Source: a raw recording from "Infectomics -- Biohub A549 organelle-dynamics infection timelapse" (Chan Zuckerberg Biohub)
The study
Live A549 human lung adenocarcinoma cells carrying a fluorescent organelle reporter and a viral-infection sensor were filmed on the Mantis label-free and light-sheet microscope. For this marker the archive has 9 Zika fields (well B2, MOI 5) and 9 uninfected fields (well A2).

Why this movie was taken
It is one field of a collection recording organelles over time with and without virus; it was not chosen for what it shows. Top panel: fluorescence, green = TOMM20 (mitochondria), magenta = mCherry sensor (infection reporter). From general knowledge, not the record, such sensors are anchored in the endoplasmic reticulum and move into the nucleus once the viral protease cuts them. Bottom panel: label-free phase of the same field, one plane. 0.186 µm per pixel; 55 frames, 30 min apart, from 3 h to 30 h after infection (taking the archive's 'hours post perturbation' as the first frame). Virus was added before filming. Fluorescence is a projection that may not span the whole cell depth, shown with fixed contrast and gamma 0.7; the brightest parts can saturate. Bleaching, drift and focus are uncorrected. Fields of one well can overlap, so they are not independent replicates.

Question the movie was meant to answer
Do sensor signal, mitochondria and cell appearance change over these hours in the Zika-exposed well, and if so, when and in which cells?

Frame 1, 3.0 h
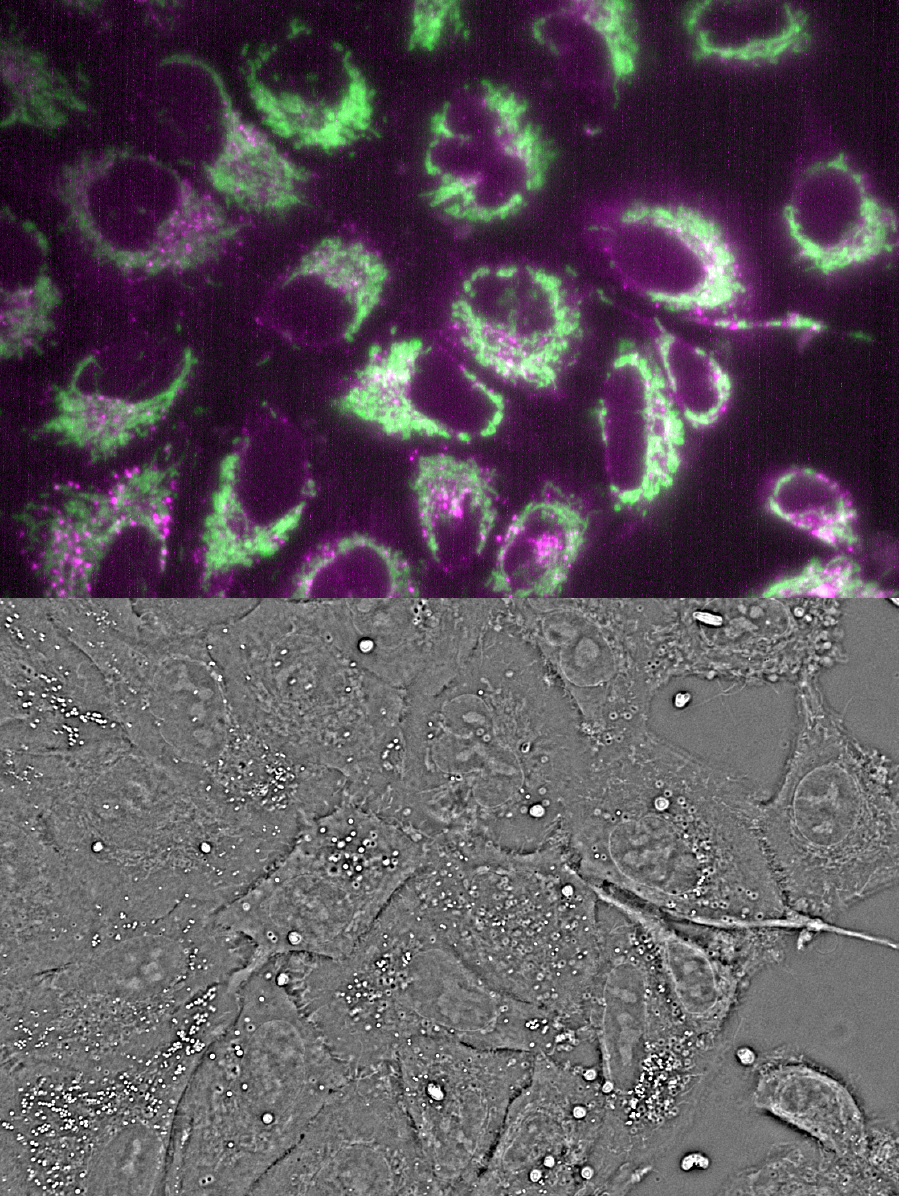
These A549 lung carcinoma cells are a nearly confluent epithelial sheet at 3 h, spread flat, with intact nuclei and distinct nucleoli in phase. None shows clear signs of virus-induced change. TOMM20, a receptor of the import complex in the mitochondrial outer membrane, outlines mitochondria packed around each nucleus and usually heaped on one side, where microtubules probably gather them. Some extend into a thin process between cells at the sheet's edge. Dense refractile granules, probably lipid droplets or endolysosomes, cluster in several cells.

Zika is known to enter by endocytosis, release its RNA and translate a polyprotein at the ER, where NS2B-NS3 protease cuts it and replication compartments form. If the sensor works as such reporters usually do, that protease would free mCherry from the ER to enter the nucleus, so nuclear signal would report viral translation and protease activity rather than entry.

Here nuclei remain dim, and mCherry lies in the cytoplasm as faint haze and perinuclear puncta. The puncta vary greatly between cells and may be sensor held in lysosomes or aggregates, so their brightness alone is not evidence of infection. This fits the hours before much viral protein accumulates, although the frame cannot show which cells have taken up virus.

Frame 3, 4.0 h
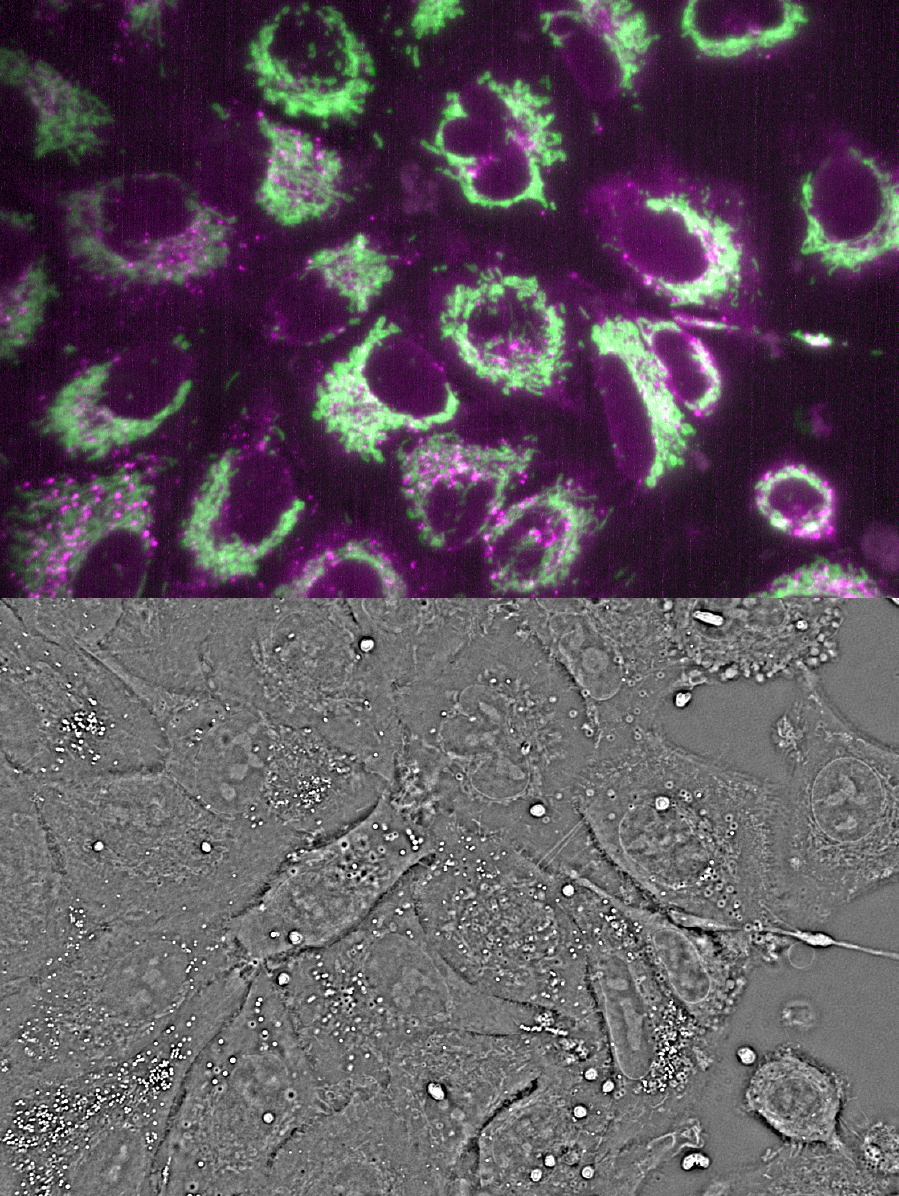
The infection sensor has not responded yet: nuclei stay as dim as at 3 h in every cell, so no cell shows evidence of viral protease activity. What the cells do over this hour looks like ordinary epithelial housekeeping. Mitochondria keep their perinuclear heaps, but their outlines are redrawn every half hour as tubules extend, retract and slide around the nucleus, probably through motor transport along microtubules and some fusion and fission. In two neighbouring cells low in the sheet, mCherry puncta that were clustered beside the nucleus scatter among the mitochondria, the sort of movement expected of endolysosomes.

At the free edge, a lone cell draws in and becomes rounder, its mitochondria closing into a ring around the nucleus. The long process nearby thins, and its string of mitochondria gathers into one swelling, probably as the process is stretched or retracts. Neither change needs infection: loosely attached edge cells often change shape, and the sensor gives no support for a viral cause.

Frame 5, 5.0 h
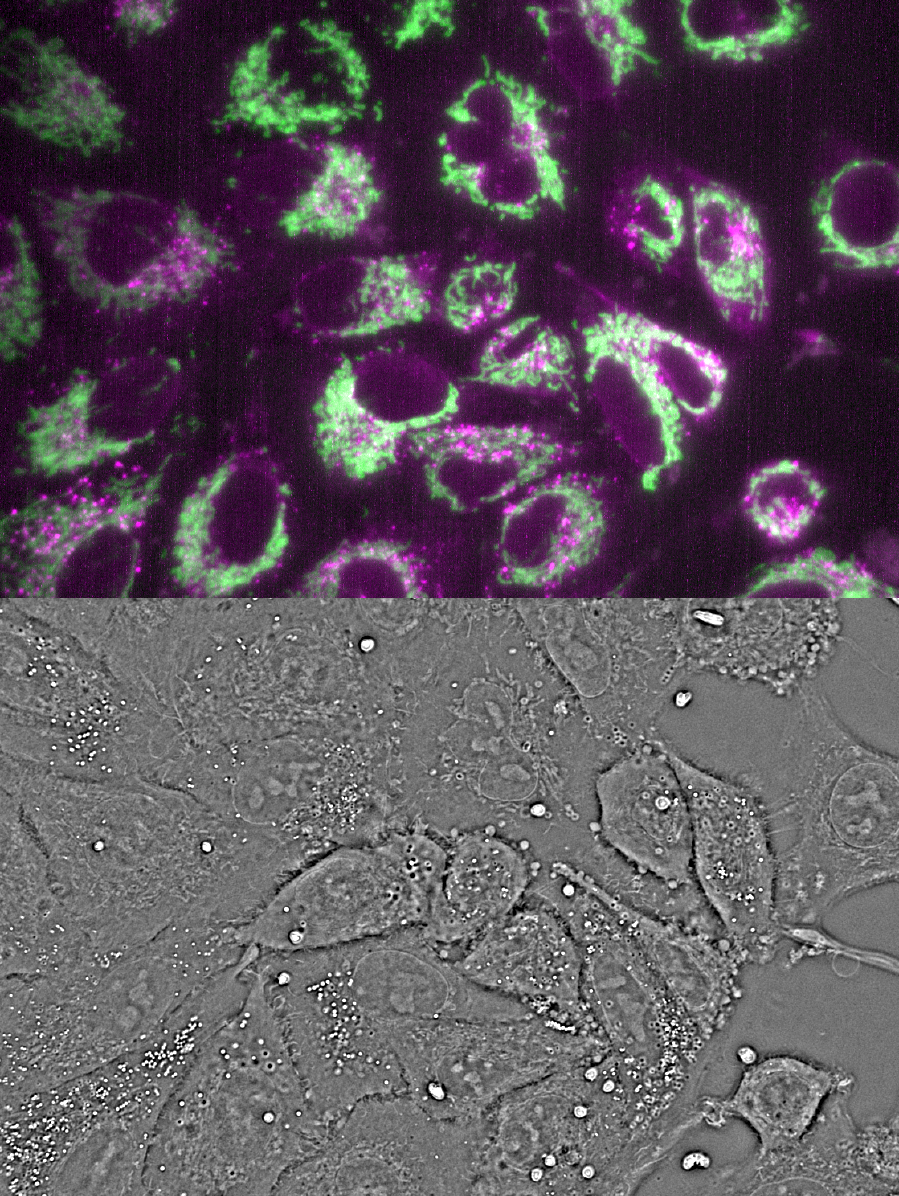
Two cells divide within this hour, so some cells in this well are still cycling 5 h after virus was added. One lies in the middle of the sheet and the other beside the free edge. Both are spread at 4 h, rounded by 4.5 h and replaced by pairs of small, adjoining cells at 5 h. Rounding probably reflects adhesion release plus actomyosin tension and osmotic swelling, which in other cells make room for the spindle. Chromosomes are unlabelled, so their segregation is inferred.

The central cell's mitochondria scatter into short pieces as it rounds, consistent with mitotic fission and dispersal, and all four daughters inherit mitochondria and mCherry puncta. The daughters are beginning to flatten.

The infection sensor still shows no clear nuclear accumulation, so productive infection remains unproven in any cell. At the edge, the lone rounded cell becomes angular and extends protrusions, which favours reversible shape change over dying. The thin process has lost its link to the sheet and its bright mitochondrial swelling, but a strand with a ragged tip and faint mCherry still lies over the bare substrate, so it has withdrawn only in part.

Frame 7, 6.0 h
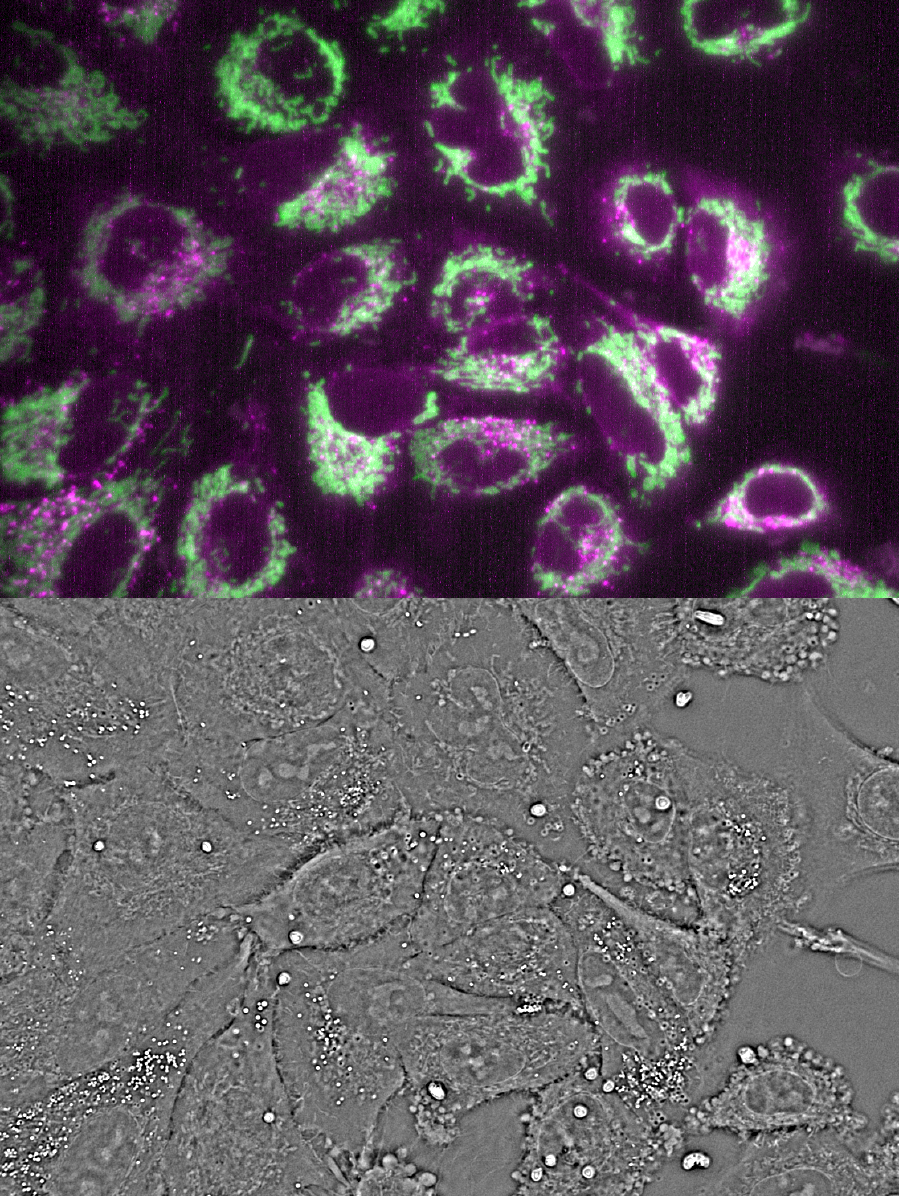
The two newborn pairs are re-entering interphase. In the central pair, both cells flatten against their neighbours and enlarge, while mitochondria that were compact tangles at 5 h open into more extended networks around the re-formed nuclei. This probably reflects renewed adhesion and microtubule-based spreading, perhaps with fusion. The edge pair also flattens, its smooth, angular outlines giving way to knobbly margins by 5.5 h.

The lone edge cell spreads too, elongating before acquiring a similar margin around a broad nucleus, further support for reversible shape change. These knobs could be blebs or ruffles formed as the cortex extends; a neighbouring edge cell already had them, so they are not specific to division or infection.

Two more cells round up at the limits of the view. At the left margin, a half-visible cell is round and ringed by retraction fibres at 5.5 h and no longer round at 6.0 h, when small blebs line the spot: probably another division. At the sheet's lower edge, a cell contracts by 5.5 h, leaving radial retraction fibres and bunched mCherry puncta, then largely leaves view, exposing bare substrate. Mitotic rounding or detachment could explain this. Nuclear mCherry remains no brighter than the surrounding cytoplasm, so the sensor still gives no evidence of protease activity.

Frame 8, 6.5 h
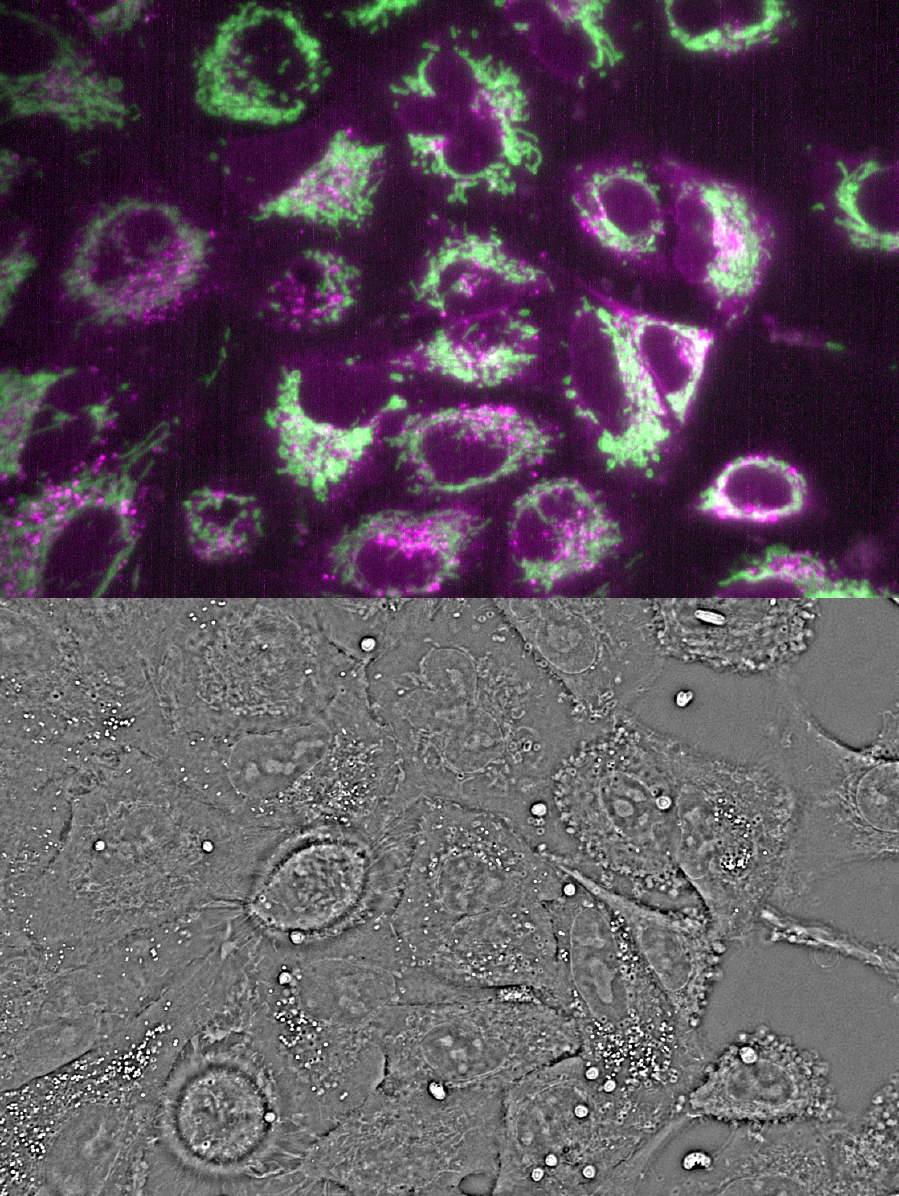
Two more cells are entering mitosis, so the sheet keeps proliferating. One lies beside the recently divided central pair, the other lower in the sheet. Both were flat at 6.0 h and are now compact and ringed by radial fibres still anchored to the substrate, as expected when adhesions are dismantled while retraction fibres remain. Their mitochondria, extended around interphase nuclei half an hour ago, are now short pieces in a small rim, matching the first dividing cell. Mitosis is the likeliest reading, but without a chromosome label it needs daughters to confirm it.

At the lower edge, a cell with perinuclear mitochondria and bunched mCherry puncta spreads over the bare substrate. If it is the cell that contracted, or its daughter, reversible rounding or division becomes more likely than the detachment considered earlier.

Nuclei remain dim in mCherry, so the infection sensor still shows no evidence of protease activity.

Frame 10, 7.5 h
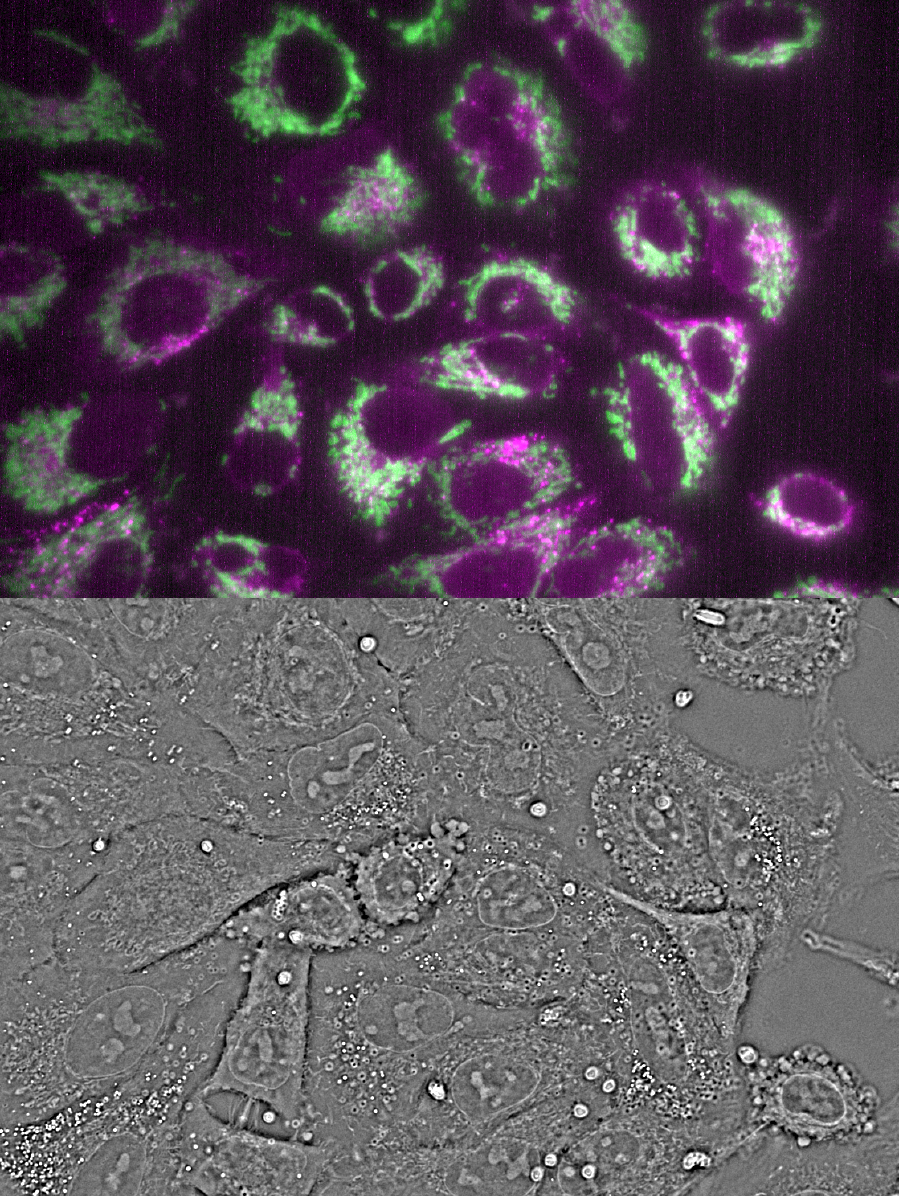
Both rounded cells have divided, confirming mitosis and bringing the visible divisions to at least four since 3 h. By 7.0 h each has been replaced by two small, ragged-edged cells; the upper pair's lobed surfaces fit the cortical blebbing known around cytokinesis. By 7.5 h, daughters of both pairs show nuclei with nucleoli, and their mitochondria have gone from compact clumps to perinuclear rings or one-sided heaps, so interphase organisation returns within about an hour.

The pairs spread differently. The upper sisters stay small, adjoining and knobbly, while the lower sisters pull apart and one elongates. Thin strands still span the gap between them, probably retraction fibres or membrane tethers. The lone edge cell compacts again, continuing its reversible shape changes.

Faint mCherry haze overlies several nuclei, including those of new daughters, but shows no distinct nuclear accumulation. The sensor therefore still does not identify a productively infected cell, and these divisions say nothing about whether the dividing cells carry virus.

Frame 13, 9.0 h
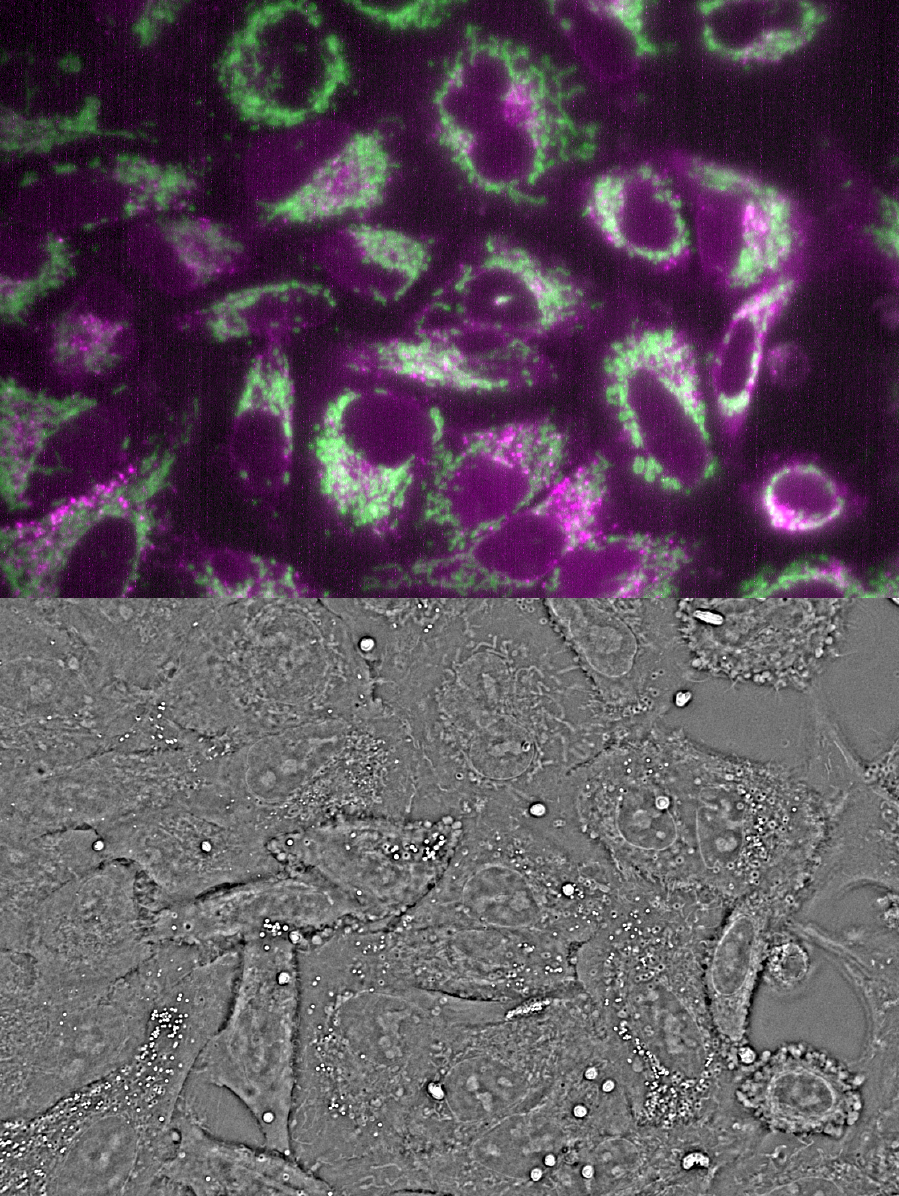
A fifth clear division shows that cells in this sheet are still cycling. A broad cell beside the upper sisters is flat at 7.5 h and round by 8.0 h, with its mitochondrial network dispersed. By 8.5 h two daughters have replaced it, and by 9.0 h they are flattening. The upper sisters spread and lose most of their knobs, supporting a transient post-mitotic surface, while the strands spanning the gap beside the lower sister disappear.

At the free edge, a triangular cell withdraws its side process and narrows into a spindle. A small round body with faint mCherry appears beside it by 8.5 h, probably a bleb, a shed fragment or a retracted process tip.

In the elongated cell nearby, some mitochondria become rounded loops with hollow TOMM20 outlines, suggesting swelling or curling. One cell cannot tie this to Zika.

The infection sensor may be starting to respond low in the sheet. In the uppermost of three adjoining lower cells, nuclear mCherry rises by about a third from 7.5 to 9.0 h, and its two neighbours' nuclei also stand out, while the elongated and granule-rich cells' nuclei do not rise. Background haze also rises slightly, so protease activity remains unproven.

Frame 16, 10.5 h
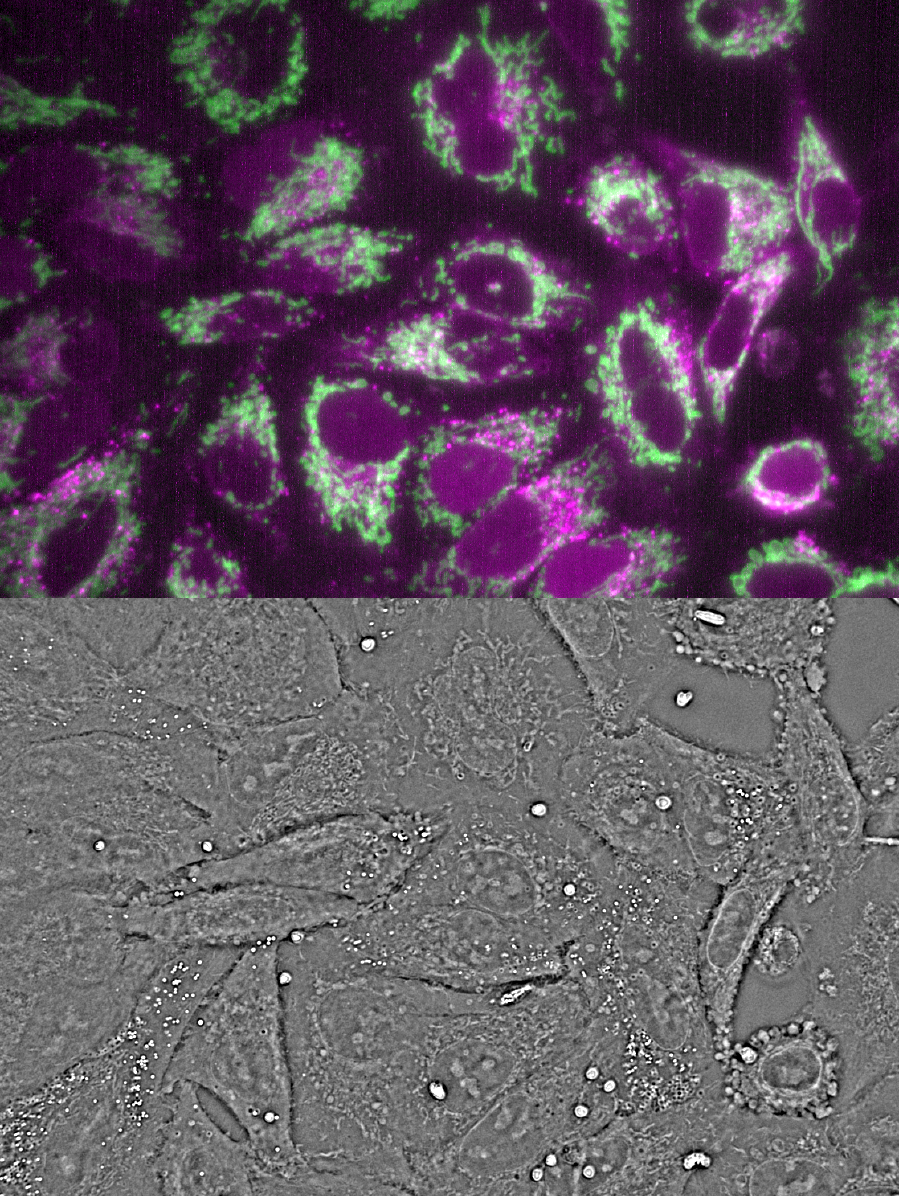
The infection sensor now gives its first credible sign of a response, in only some cells. From 9.0 to 10.5 h nuclear mCherry rises by roughly a third in three adjoining cells low in the sheet and in the compact edge cell, whose nucleus was darker than its cytoplasm at 9.0 h, and by about half in their neighbour with mitochondria heaped on one side, which started dimmer. The elongated and granule-rich nuclei and the one with a bright central spot change little. Uninfected fields show a slight overall rise in mCherry haze over the same period, so part of the gain is probably shared, but that cannot explain the selectivity. Protease-released sensor entering the nucleus would, making these cells candidates for viral translation, although changes in thickness or sensor expression remain possible.

Those cells keep organised perinuclear mitochondria, so any early response precedes obvious mitochondrial collapse. The elongated cell retains hollow mitochondrial loops without a comparable nuclear rise, which does not support linking them to infection.

Meanwhile, a spindle-shaped cell moves into the gap at the free edge, its mitochondria stretched along its long axis, and a broad cell advances below it, covering bare substrate.

